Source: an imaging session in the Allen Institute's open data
# A small turn of the eye changes which somatostatin cells answer a familiar picture most strongly

Somatostatin interneurons are often described as the cortex's averagers: they collect excitation from a wide area and return a blanket of inhibition. In one mouse watching eight familiar photographs, 24 of these cells did behave as a block in some ways. Those in primary visual cortex nearly all ignored the same two pictures, and running roughly doubled responses throughout the group.

How strongly each cell answered the other six pictures, however, depended closely on where the eye pointed. Two viewings of a picture half an hour apart gave much the same pattern of activity across cells if the eye was in the same place. Two viewings minutes apart gave only weakly related patterns if the eye had moved by the size of one ordinary saccade. These cells probably sample the scene more finely than their reputation suggests, and part of their apparent unreliability comes from the eye.

## The cells and the experiment

Other work has established that somatostatin (Sst) cells inhibit the dendrites of pyramidal neurons, are excited mainly by pyramidal neurons in the surrounding cortex, and exchange inhibition with a second class of interneuron, the VIP cells. They respond well to large stimuli (Adesnik and colleagues, 2012) and need high contrast (Millman and colleagues, 2020).

In this Allen Institute session, a six-month-old male mouse expressed the calcium indicator GCaMP6f in its Sst cells. Seventeen cells lay in primary visual cortex (V1) and seven in the neighbouring lateromedial area (LM). Each area was imaged about 11 times a second at two depths: about 230 µm, in layer 2/3, and 306 to 320 µm, probably near the top of layer 4.

The mouse had learned to lick for water when a picture changed, and had seen these pictures in 42 earlier sessions. This was its first passive imaging session, with the spout withdrawn and no reward. For an hour, a picture flashed for 250 ms every 750 ms, typically a dozen times before another replaced it. There were 357 changes and 198 omitted flashes. Five minutes of grey screen came before and after, followed by ten showings of a 30-second film. The head-fixed mouse alternated between standing still and fast running, at a median of 49 cm/s, and ran during 37% of flashes.

A response here is the rise in a cell's calcium signal after a flash. It typically began at about 60 ms and peaked at 230 to 290 ms. Pictures are named by their numbers in the Allen collection.

## 1. Two familiar pictures pass almost without Sst activity in V1

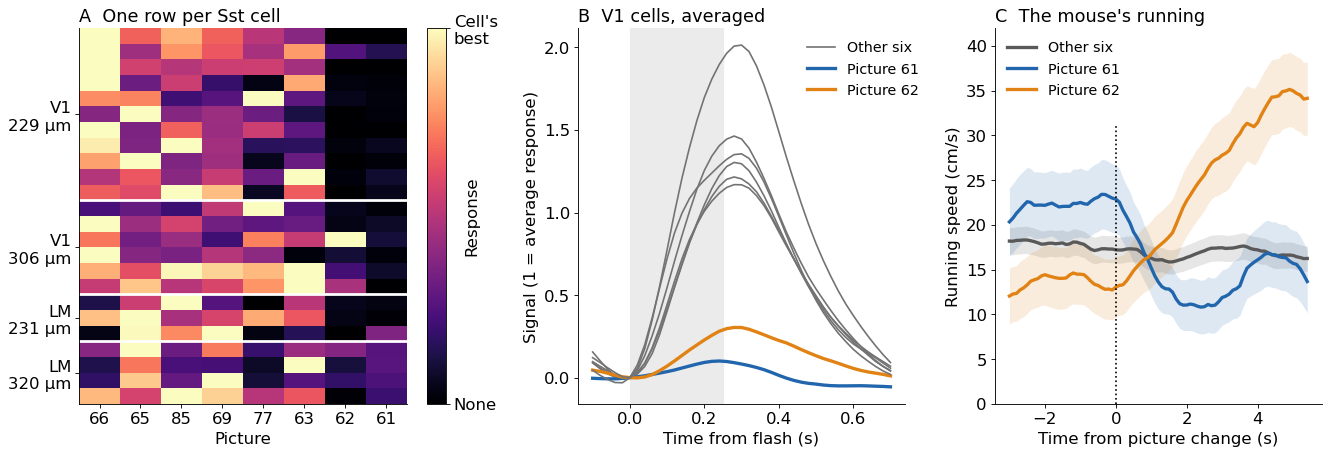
Six pictures each drove between 19 and 24 of the 24 cells. Pictures 61 and 62 were different (panels A and B). They were the two weakest stimuli for 15 of the 17 V1 cells, where unrelated preferences would give that result in fewer than one cell. The median V1 cell responded to them with 9% of its response to the other six. Neither running nor any of the eye's usual positions brought them close to the rest.

This shared gap accounts for most of what the V1 cells' preferences had in common. Across all eight pictures, the preferences of two cells correlated at 0.48 on average. Across the six effective pictures, they correlated at only 0.11. The cells agreed on whether to respond, but differed over which effective pictures they favoured.

The gap is unlikely to come from stray light from surrounding fibres, since the V1 figure stayed between 6% and 10% whether that background was fully subtracted or left in. It was shallower in LM, where the two pictures evoked 37% of the response to the others and ranked last for only two of seven cells. Picture 77 was about as weak there, perhaps because the LM cells watched a different part of the screen.

The likeliest explanation is that pictures 61 and 62 put little contrast on the part of the retina that feeds this patch of V1. Neighbouring Sst cells draw on overlapping pools of pyramidal cells, and would fall below threshold together. This is a guess, because the pictures themselves were not available for inspection. Whatever the cause, equal familiarity did not bring equal Sst activity.

## 2. Eye position reshuffles the cells' preferences

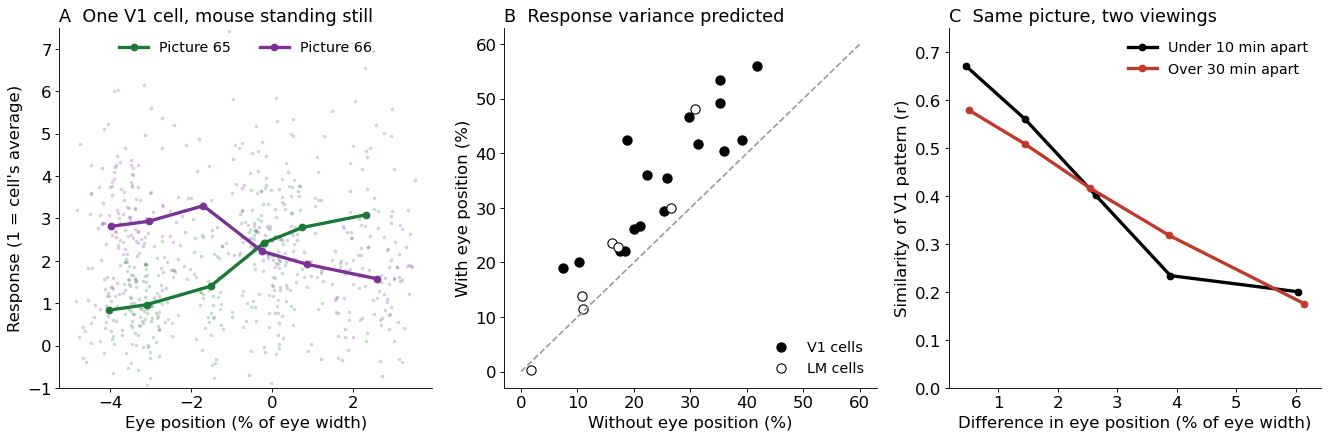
The eye made about 340 horizontal saccades during the hour and often held its new position for many seconds. A typical saccade moved the pupil by 4.5% of the width of the eye opening. That is probably 5 to 9 degrees, although the angle was not calibrated.

Panel A shows a particularly clear example of the consequence, with the mouse standing still throughout. With the eye to one side, this cell responded about three times as strongly to picture 66 as to picture 65. With the eye to the other side, it responded twice as strongly to 65 as to 66.

Some dependence on eye position was nearly universal (panel B). Picture identity, running, pupil size and recent flash history together predicted 25% of the median V1 cell's flash-to-flash variance, on held-out presentations of the six effective pictures. Allowing each picture's response to depend on horizontal eye position raised this to 36%. In LM the figure rose from 16% to 23%. In 23 of 24 cells, the improvement exceeded that from any of 100 time-shifted copies of the eye record.

The effect was specific to the picture. In all 17 V1 cells it predicted responses better than a single eye-position gain applied to every picture. It also did better than letting preferences vary with arousal or with time. Measured movement of the brain added almost nothing, and nor did vertical eye position, which varied far less.

Gaze mostly reweighted the cells rather than switching them on and off. Of 93 pairings of a V1 cell and an effective picture that gave a response at rest, 75 did so on both sides of the eye's range, but about a third changed more than twofold. The patterns for pictures 65 and 69 were thoroughly rearranged, while that for picture 63 changed little.

Twenty-five saccades provided a natural experiment, because they fell in the middle of a series of identical flashes while the mouse kept running or kept still. V1 responses changed over the next two flashes in the way expected from other presentations. Predicted and observed changes correlated at 0.50, while shuffled pairings never exceeded 0.29.

The probable mechanism is simply that the picture slides across the retina, moving edges into some receptive fields and out of others. The surprise is how little movement is needed in cells known for pooling. It fits the report that Sst cells are sensitive to how well a stimulus is centred (Dipoppa and colleagues, 2018). Only a test that moved the picture under a steady eye could fully exclude a signal about eye position itself.

## 3. Preferences hold for the hour when the eye holds

Time did less than gaze to the pattern of responses across V1 cells (panel C above). Two viewings of a picture, each averaged over about ten flashes with the eye within 1% of its width of the same position, gave patterns that correlated at 0.67 when under ten minutes apart. At more than thirty minutes apart they still correlated at 0.58. Viewings under ten minutes apart, with the eye displaced by more than about 3%, correlated at only 0.22. Patterns for different pictures were essentially unrelated.

Single cells behaved the same way. Eighteen of 24 kept their favourite picture from the first half hour to the second, close to the 20 that kept it across random halves of the session. Only 13 kept it between the two sides of the eye's range. With the mouse standing still, 20 kept their favourite across time and 12 across eye positions.

The size of responses was less steady. Between the first and last ten minutes, three cells more than doubled and seven fell by more than half. These trends tended to follow the cells' resting brightness (rank correlation 0.7), so a slow shift of focus probably caused much of them. Flash responses in this account are corrected for those trends. Without the correction the contrast is narrower, with similarities of 0.41 after half an hour and 0.28 after a gaze shift.

The likely reading is that each cell's excitatory inputs stayed essentially fixed, as might be expected after weeks with the same pictures. Some real drift, especially in response size, remains possible.

## 4. Arousal amplifies visual responses, and drives two cells strongly on a blank screen

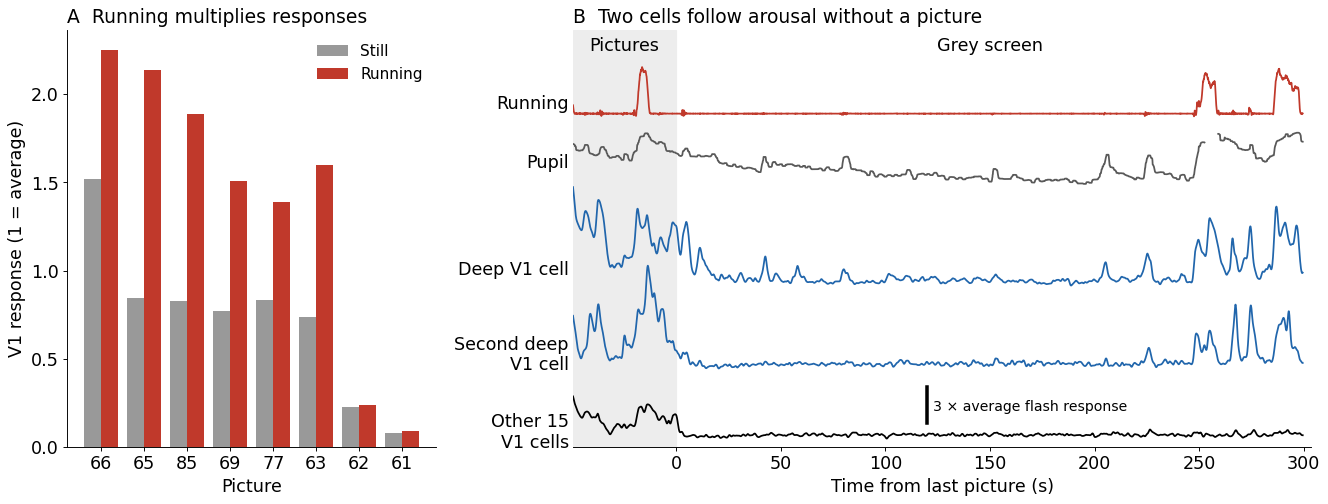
Running raised the median cell's response to the effective pictures 2.0-fold (95% interval 1.8 to 2.2), with a significant increase in 23 of 24 cells. V1 and LM were alike, at 1.9 and 2.1. Running left the V1 responses to the two weak pictures almost unchanged (panel A), so it amplified strong visual drive rather than adding a fixed amount.

The eye tended to move when running began. At 99 starts from rest, it shifted one way 52 times and the other way 11 times. Gaze explains little of the amplification, which was still 1.8-fold at matched eye positions. It does explain part of an apparent change in tuning: preferences during running and rest correlated at 0.87 overall, and at 0.94 within a common range of eye positions.

Running was not required. When the mouse stood still, responses were 1.4 times larger with a wide pupil than with a narrow one, for a 19% difference in diameter. All 24 cells changed in that direction. Pupil size did not account for the running effect either, which remained 1.8-fold at matched diameters.

On a grey screen most cells were nearly silent, running or not. Two cells in the deeper V1 plane stood out (panel B). When the mouse ran during the final grey period, their signals rose by 3.6 and 2.1 times their average flash response, against 0.7 for two of their neighbours and 0.06 for the median cell. They also followed the pupil in that period (correlations 0.63 and 0.46), and one responded at brief dilations without running. That period held only two running bouts, but the same two cells were the most excited by running in the opening grey period, when the mouse rarely stopped. They were also the V1 cells most responsive to picture 62, even at rest.

A well-known model has running excite VIP cells, which then silence Sst cells. The present cells went the other way, as Dipoppa and colleagues (2018) found for large stimuli. Stronger excitation probably outweighs any added VIP inhibition. That study also found most Sst cells activated by running on a grey screen, which was uncommon here. The effect reversed in darkness, so even these two cells may need the light of the screen. They could be a distinct subtype, perhaps one excited more directly by acetylcholine, but two cells can only suggest this.

## 5. Some cells favour a new picture, while others are slow to start

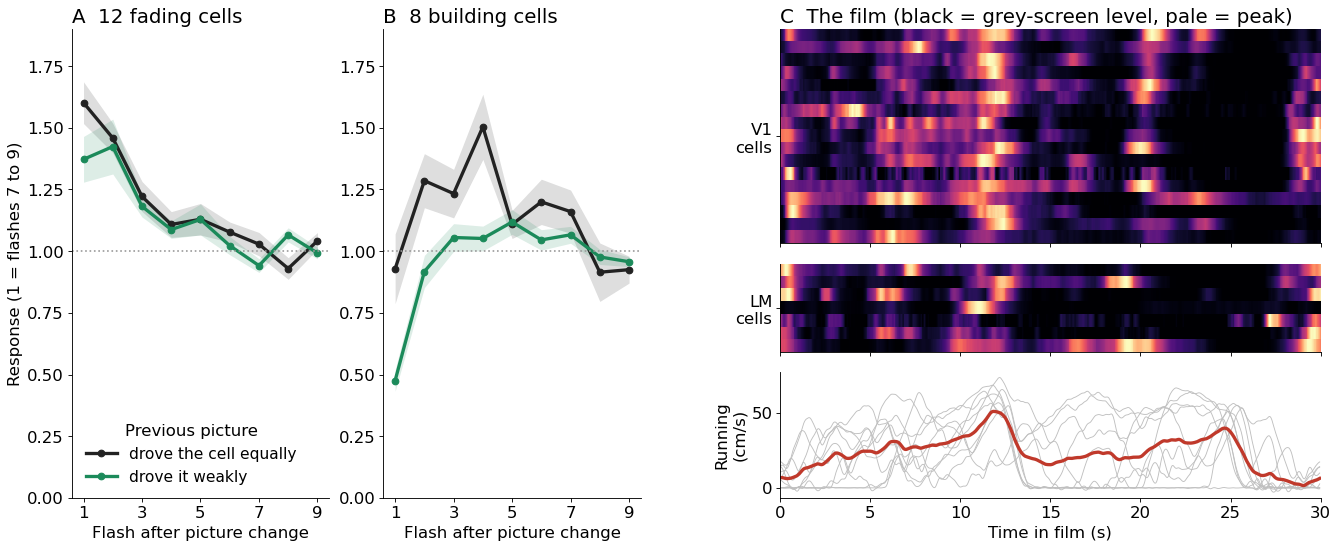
Averaged together, the V1 cells marked a change of picture only weakly. The first flash evoked about 8% more than late repeats, or 37% more when the mouse stayed still throughout. That average hides two behaviours. Twelve cells faded, falling to a median of 63% of their first response by the seventh to ninth flash. Eight built up to 158%, with most of the increase arriving on the second flash. The remaining four showed no clear trend.

The cells' ranking from fading to building held between the two halves of the session (correlation 0.82) and between separate sets of pictures (0.81). It also held when gaze and running stayed constant. Seven of the eight building cells lay in the upper planes, and eight of the ten deeper cells faded. With only two planes at each depth, that arrangement needs confirming.

Fading followed the picture itself. These cells answered a new picture more strongly even when the previous one had driven them equally well (panel A). Building depended mainly on whether the cell had just been quiet (panel B). After a picture that drove them weakly, building cells doubled their response over the repeats. After an equally effective picture, they rose briefly but ended at only 113% of their first response, a gain significant in none of them. Some slowness to start was nearly universal: in 23 of 24 cells, a first flash evoked less after picture 61 or 62 than after an effective picture, typically by about a third.

Omitted flashes evoked no clear response in any cell, and the pause did not refresh the cells. The next flash evoked a slightly smaller response than the one before the gap: 7% smaller at face value, or about a quarter smaller after allowing for lingering calcium. At face value the drop was 23% in building cells and 1% in fading cells, for which the gap was evidently too short for recovery. No cell was reliably suppressed by any picture, although cells this quiet at rest leave little room to see suppression.

Heintz and colleagues (2022) also found both trends during sustained high-contrast stimulation, with 68% of Sst cells declining and 32% increasing. Fading may be inherited from pyramidal cells that adapt to a particular picture. Building may reflect the known strengthening of excitatory synapses onto Sst cells with use. It could equally come from the indicator, which brightens less per spike when calcium starts low. Either would also weaken the response after a gap, as could VIP cells, which ramp up during omissions in this task (Garrett and colleagues, 2020). None of these inputs was recorded here.

## 6. The film drives LM strongly, but one scene leaves nearly all cells quiet

The film drove the cells reliably, with a median correlation of 0.70 between showings (panel C above). It also produced a counterpart to the two weak pictures. Around its 25th second, 22 of 24 cells fell below a tenth of their peak, to about their grey-screen level, although the mouse was running at 36 cm/s on average. Four seconds later the mouse had nearly stopped and most cells were active again. As on the grey screen, running probably had little visual drive to amplify during the quiet scene.

The median V1 cell's peak in the film was 1.8 times its peak for its best picture during running late in the session. For LM cells the ratio was 4.0. Calcium accumulates during continuous stimulation, which could explain the V1 figure but less easily the difference between areas. These few LM cells may depend more on motion or sustained input, or may have faced a livelier part of the screen. Their modest flash responses understate how strongly they can be recruited.

## 7. A picture that barely drove the V1 cells set the mouse running

Although nothing could be earned, one picture changed the mouse's behaviour (panel C of the first figure). When picture 62 appeared while the mouse was still, it began running within five seconds on 16 of 29 occasions (55%). For the other pictures it did so on 38 of 169 (22%). Starts came after a median of 2.1 seconds. Across all appearances of picture 62, speed rose by 16 cm/s, an effect present in both halves of the session and significant after allowing for eight pictures (p = 0.0003). The mouse happened to be slower before this picture, which accounts for only about 3 cm/s of the rise.

It is tempting to link this to the lack of Sst activity, but picture 61 argues against that. It drove the V1 cells even less, and if anything the mouse slowed. The film also paced the mouse, which ran at 50 cm/s on average near the 12th second and almost stopped near the end. Particular scenes may have an innate or learned meaning for this animal; the cause is unknown. Running did not enlarge the response to picture 62 itself, but a bout that outlasts one scene could amplify the cells' response to the next.

## What this session suggests

In this mouse, the scene set whether the local Sst population responded at all. Eye position helped decide which members responded most, arousal set the overall strength, and half the cells gave extra weight to a picture that had just changed. If calcium reflects their output, the pyramidal dendrites nearby received a shifting mixture of inhibition as the eye moved, even though the picture stayed the same. These are 24 cells in one animal, and neither their targets nor their inputs were observed.

